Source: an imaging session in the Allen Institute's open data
# A motor cortex neuron that was driven by the drinking it earned

One neuron in the motor cortex of a mouse was put in charge of a water port. It failed to fetch the port on 14 trials in a row, succeeded on 19 of the next 22, and then failed on 30 in a row. The middle stretch looks like sudden learning, and the end looks like sudden forgetting.

The neuron's place in its circuit suggests another account for part of that run. It belonged to a group of six cells that became active when the mouse drank. Its response built slowly and lasted as long as the licking, so it could still be high when the next trial began. One drink could therefore pay for the next, and eight of the 19 successes seem to have come this way. The other eleven needed fresh activity, which may or may not have been learned.

## The circuit and the task

The cells lay 125 micrometres deep in primary motor cortex, near the top of layer 2/3, in a 14-week-old female mouse. She carried the red calcium indicator jRGECO1a. Other work shows that such mice express it mainly in excitatory pyramidal neurons, and that its signal in visual cortex halves in 110 to 180 milliseconds (Thy1-jRGECO1a study, 2018, PMC6181368). A signal lasting seconds therefore probably means continued firing. The mouse was also prepared for imaging noradrenaline axons, but the signals here are taken to come from cortical cell bodies.

Thirty-five hand-picked cells were followed. On each trial the port withdrew and a tone sounded. Whenever the target neuron's fluorescence exceeded a threshold, the port stepped closer, about half a second later. Nine steps within ten seconds brought it into position, and a lick then released water. In published work with this task, mice improve over tens of trials, and the target changes more than most of its neighbours (motor cortex connectivity preprint, 2026, PMC12991118).

This session had three parts. In a brief warm-up the mouse received three rewards with no neuron-driven steps. The first target then controlled the port for 12 minutes and 66 completed trials. A second target took over for 7 minutes and 36 trials. How much earlier training the mouse had is unknown. Responses below are percentage changes from each cell's resting fluorescence.

## Six cells formed a drinking group

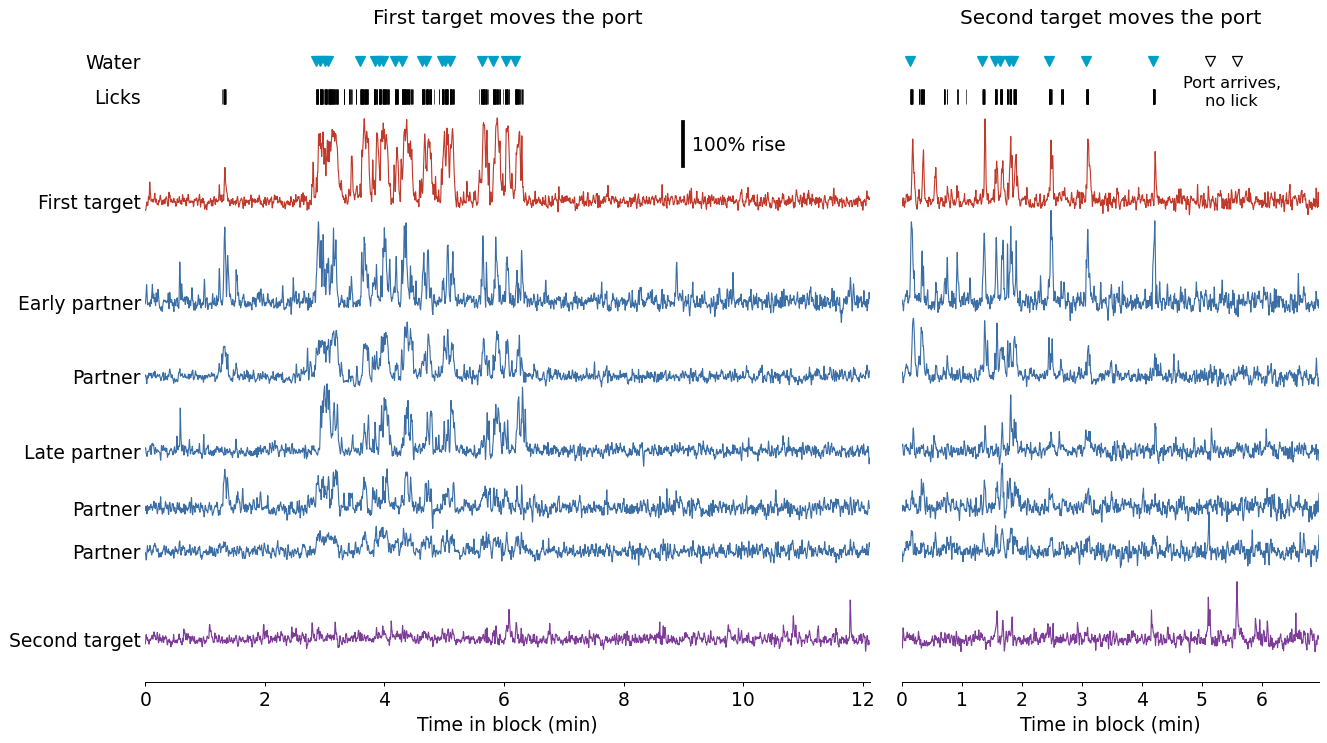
The first target and five partners rose and fell together, in step with the bouts of licking. In the first block, the target was 105% brighter during licking than at rest, and its partners were 23 to 58% brighter. The same six led again in the second block, with rises of 18 to 80%. All six exceeded chance in both blocks (p < 0.001 against lick times shifted in time). A few other cells rose weakly, by about 15% at most, and the remainder averaged close to zero.

The group predated the target's control of the port. Five of the six responded during the three warm-up drinks, the future target on the second and third. In the first block, the recent history of licking predicted 82% of the variance in the target's smoothed activity, measured on stretches of time not used to make the prediction.

The six were coupled mainly while the mouse drank. Their average pairwise correlation was 0.58 in the first block, against 0.07 among other cells. Away from licking it fell to 0.10, barely above the 0.08 of the others. This pattern fits a shared input that switches on with drinking. It gives little sign of an assembly that ignites by itself, although weak coupling would be hard to see in quiet cells.

Licking does move the brain, but movement did not explain the group. When the tissue shifted by more than a micrometre without licking, the six brightened by 2%. When the mouse licked and the tissue shifted less than that, they brightened by 52%. A general glow from surrounding fibres should have lifted the other cells too. The six also had independent frame-to-frame noise, so they were not copies of one cell.

## The group built up over seconds of drinking

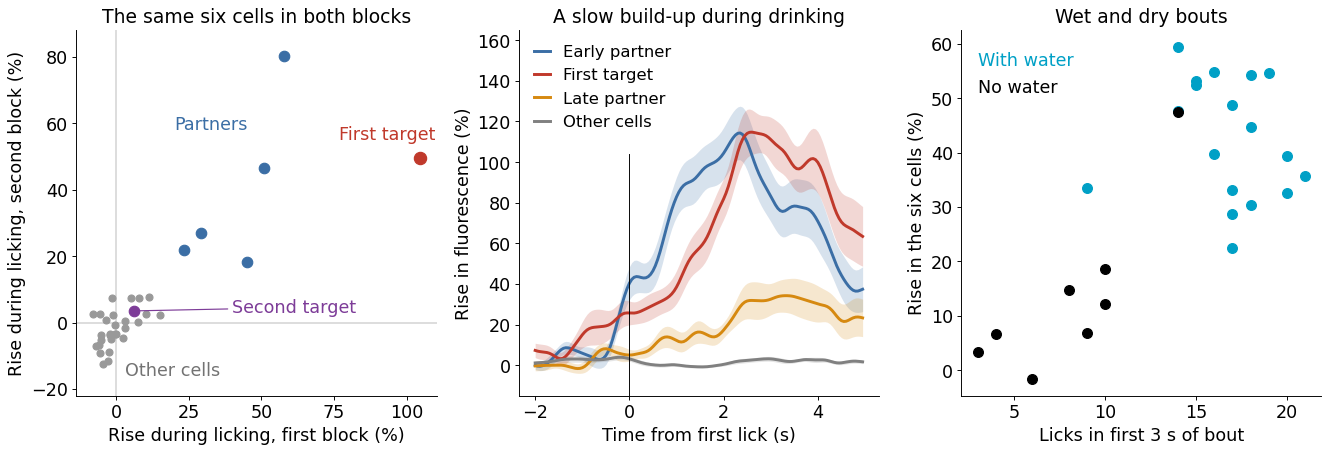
The tongue struck the port about six times a second, but the cells followed a much slower course (middle panel; shading shows standard errors). Across 18 rewarded bouts that began after a pause, one partner reached half its peak at the first lick. The strongest partner, marked as early in the figures, did so at 0.7 seconds. The first target reached half its peak at about 1.7 seconds and levelled off by 2.6 seconds. The latest partner reached half its peak at about 2 seconds.

The decline that follows largely reflects the port being withdrawn, which cut many drinks short. On the eleven drinks when the port stayed, the target remained high for up to ten seconds. On nine of them it fell within a second of the last lick.

The exact order of recruitment is uncertain for the weaker cells. The target's lag behind the strongest partner was firmer, at about one second (95% interval 0.35 to 1.5), and it was also present in the second block, when the target had no control of the port.

The group waited for the mouse to act. On five trials the port arrived and the mouse delayed licking for 1.4 to 3.8 seconds. The average of the six stayed within about 8% of rest during the wait, then rose by 38 to 62% once she drank. Arrival of the port was not enough to drive them.

Whether water itself mattered is unresolved. The group rose by 42% in the 18 rewarded bouts and by 14% in eight bouts with no water delivered. However, the dry bouts held about half as many licks, and the most vigorous one drew a full response of 48%.

Other work shows that neurons in the tongue and jaw region of mouse motor cortex encode the direction of licking (tongue-jaw motor cortex study, 2019, PMC6859494). Most of the activity here came too late to start a bout. A reasonable guess is that it reflects sustained mouth movement, swallowing or sensory feedback from the mouth.

## One drink could pay for the next

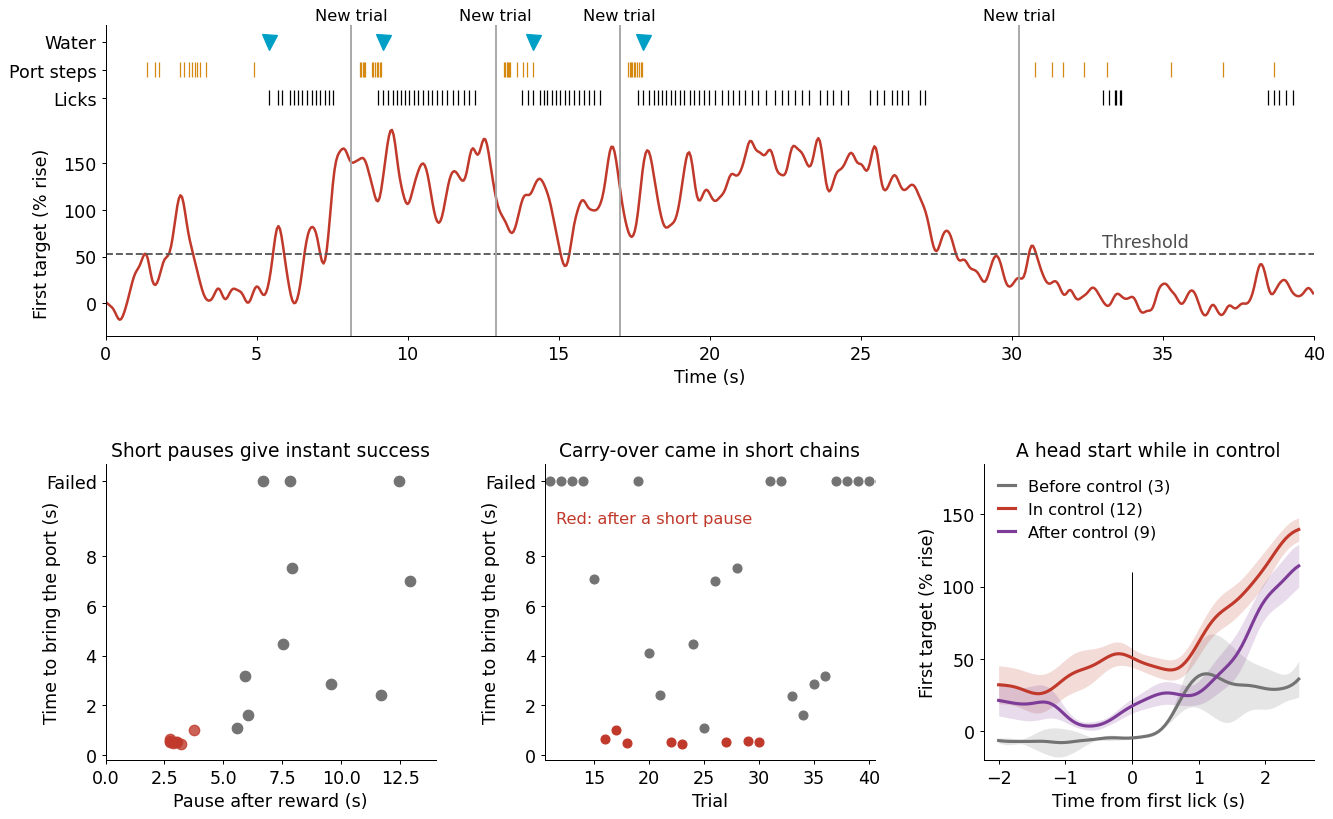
The task had a safeguard against leftover activity. After a reward, the target had to fall below threshold for 0.2 seconds before another trial could start. But the check began only 1.25 seconds after the water, and it saw a signal half a second old. A slowly rising cell could pass while still climbing, or during a brief dip. The next trial then began 1.3 seconds later, as little as 2.7 seconds after the reward.

By that time the first target was fully active. Between 2.4 and 3.2 seconds after every one of its 19 rewards, it stood 94 to 170% above rest. The threshold was about 50% above rest. The top panel shows the result: one burst without recorded licking earned the first reward, and three more rewards followed within 13 seconds.

Eight times, the next trial began within four seconds of a reward (lower left panel). The target entered those trials 150% above rest on average, and all eight brought the port in 0.5 to 1.0 seconds from the tone. Given the delay in the apparatus, much of the activity that won these trials came before the tone.

The other eleven times, the target's sustained activity held the next trial back for 5.6 to 12.9 seconds. By then it had fallen to 32% above rest. Three of those trials failed, and the other eight took 1.1 to 7.5 seconds (p < 0.001 against the short pauses).

The same carry-over existed when it earned nothing. Had the first target still been connected in the second block, its recorded activity, adjusted for dimming, would have fetched the port within about a second on two or three of nine trials following a reward. It would have done so on none of the other trials. The feedback loop thus probably ran through the body and the apparatus: water led to drinking, drinking drove the neuron, and the neuron fetched more water.

## The target fell silent when drinking stopped

All 19 rewards fell within 200 seconds. Success followed 16 of the 19 successes, but only 3 of 46 failures. During the run, the target spent 51% of its time more than 50% above rest. In the nearly six minutes afterwards it spent about 0.1% of its time there. The port averaged 1.4 steps per trial of the nine needed, and the mouse made no further contact with it.

The cell had not been lost. It rose by 126% after the first reward of the next block, about nine minutes after its last drink. Nor had the mouse finished drinking, since she took nine more rewards. The focus did drift by a few micrometres, but mostly from about 50 seconds after the collapse. Its return during the last four trials brought no recovery. The target's resting brightness also fell by roughly 15% over the block, which would have made a restart harder.

A break in the loop is not enough to explain the collapse. Carry-over never won more than three trials in a row, and the last four successes all followed a failure or a long pause (lower middle panel above). What disappeared was the fresh activity that had repeatedly restarted the loop. A fall in arousal or effort is a plausible cause, but without a measure of pupil or body movement it remains a guess.

## The evidence for learning is thin

Eleven of the 19 successes followed a failure or a long pause, and so depended on more than the previous drink. Away from recorded licks, the target was more than 50% above rest for 6% of the time during the run. Before the run the figure was 0.2%, and no partner exceeded 1.3% during it.

These bursts resemble the selective gains reported for this task. However, successful periods are by definition those when the target was active, and licks that missed a distant port went unrecorded. On nine of the eleven trials the tongue touched the port before it was in position, so some bursts may have accompanied attempts to drink.

The drinking response itself gave little sign of strengthening (lower right panel above, with numbers of bouts in brackets). Over the first two seconds of a bout it averaged 22% in the warm-up, 66% while the target controlled the port, and 38% afterwards. But while in control, the target had just fetched the port, and was already 49% above rest in the second before the first lick. Its further rise was 16 percentage points, against 28 in the warm-up and 32 afterwards.

The response may have come to rise earlier as the run went on, but this depends on which drinks are counted. Its first two seconds grew across twelve separated bouts (rank correlation with time 0.80), though not reliably across all 19 rewards (0.31, p = 0.2). The level it finally reached did not grow. Whatever was gained did not keep the neuron working through the next 30 trials.

## The second target had little such support

The second target lay outside the drinking group and brightened by only 3% during licking in its own block. It produced about a dozen clear bursts in seven minutes. It brought the port in on 11 of 36 trials, taking a median of 6.6 seconds. Five of those successes came in a row. After three of the five drinks the cell stood 37 to 45% above rest, and its two fastest trials followed, so it too may briefly have gained from carry-over.

Much of its other progress was probably measurement noise. The threshold sat only 1.7 standard deviations of single-frame noise above rest, and just 56 of 235 approach steps followed a clear burst. As the whole field dimmed by 16%, steps on failed trials fell from 7.5 to 3.6. Small, unresolved spikes may have contributed, but this block offers no firm evidence of learned control.

The cell's two largest bursts, 123% and 156% above rest, came in the last three minutes, when the mouse had stopped licking altogether. Both brought the port to her, and both times she ignored it. The drinking group's average stayed within about 5% of rest. The neuron's largest bursts therefore went unrewarded, which shows that a target can satisfy the task without the animal acting on the result.

## Two cells kept following the trials while the mouse waited

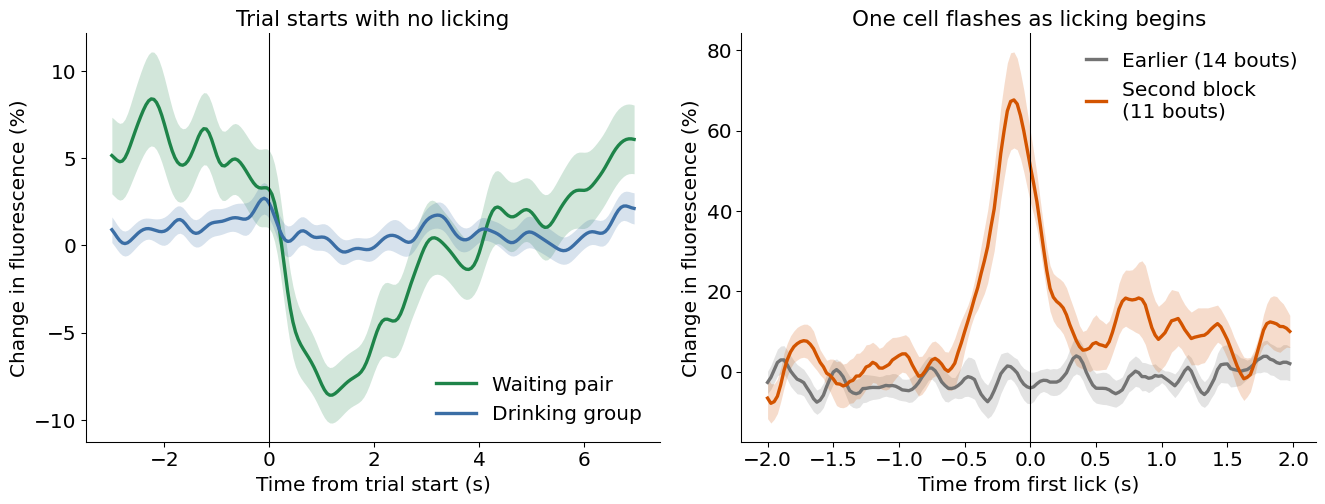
The circuit was not uniformly quiet during failure. Two cells outside the drinking group showed slow, continuing fluctuations. Their correlation, 0.33 in the first block and 0.32 in the second, was the highest of 378 pairs outside the group both times.

This waiting pair dimmed when a new trial began (left panel). Across 66 trial starts with no licking nearby, the two fell by 14% and 11% (both p < 0.0001). They reached their low point after about 1.2 seconds and recovered over the next five. The drinking group barely changed. One of the pair still dipped by 9% during the final 30 failures, so trial events were reaching motor cortex even while the first target was silent.

The trigger could be the tone, the withdrawal of the port, or both. One cell dipped on six of seven trials when the port had not advanced and so had no distance to withdraw, which points to the tone. Yet both dipped by about 22% after long withdrawals, against 11% and 4% after short ones, although long withdrawals were also commoner in the second block. Brief inhibition of ongoing firing could produce these dips. So could the interruption of a behaviour such as whisking toward the port.

## One cell flashed as licking began

The sharpest signal at the start of an action came from a cell with no sustained drinking response (right panel). In the second block it flashed at the start of 9 of 11 licking bouts, including dry ones. The average flash peaked near 70% above rest, about 0.15 seconds before the tongue touched the port, and lasted roughly a third of a second. It exceeded chance even allowing for a search through all 35 cells (p < 0.001).

Unexpectedly, the same cell gave no such flash at the start of 14 bouts earlier in the session. This need not mean that it acquired a new role. It flashed as strongly without any recorded licking 26 times in the first block and 18 times in the second, but never during the run of rewards, where most of the earlier bouts fell.

In the second block, its flash was larger after longer breaks from licking (rank correlation 0.85). It may therefore mark a switch from stillness to movement, which would have been rarer during the busy run. Two earlier bouts also followed long breaks and drew no flash, so this cannot be the whole explanation.

The lead is short enough to coincide with the jaw opening, and it is within the uncertainty of the clocks. Other cells outside the drinking group changed by about 1% on average at that moment, but a brief tissue movement affecting this one cell cannot be excluded.

## What this session adds

In one small, selected sample from one mouse, neighbouring neurons divided up a simple behaviour. Two followed the waiting period, one sometimes marked the start of licking, and six built up through the drink. A neuron's existing role appears to have shaped what happened when it was given control. The two targets succeeded about equally often, on 29% and 31% of trials, but the drinking neuron won its rewards in one rapid, fragile run. The sparsely active neuron mostly won slowly, although it was tested later, in a dimmer field and probably a less thirsty mouse. If the feedback account is right, a pause of ten seconds or so after every reward should abolish the instant successes and leave whatever control the mouse had really learned.

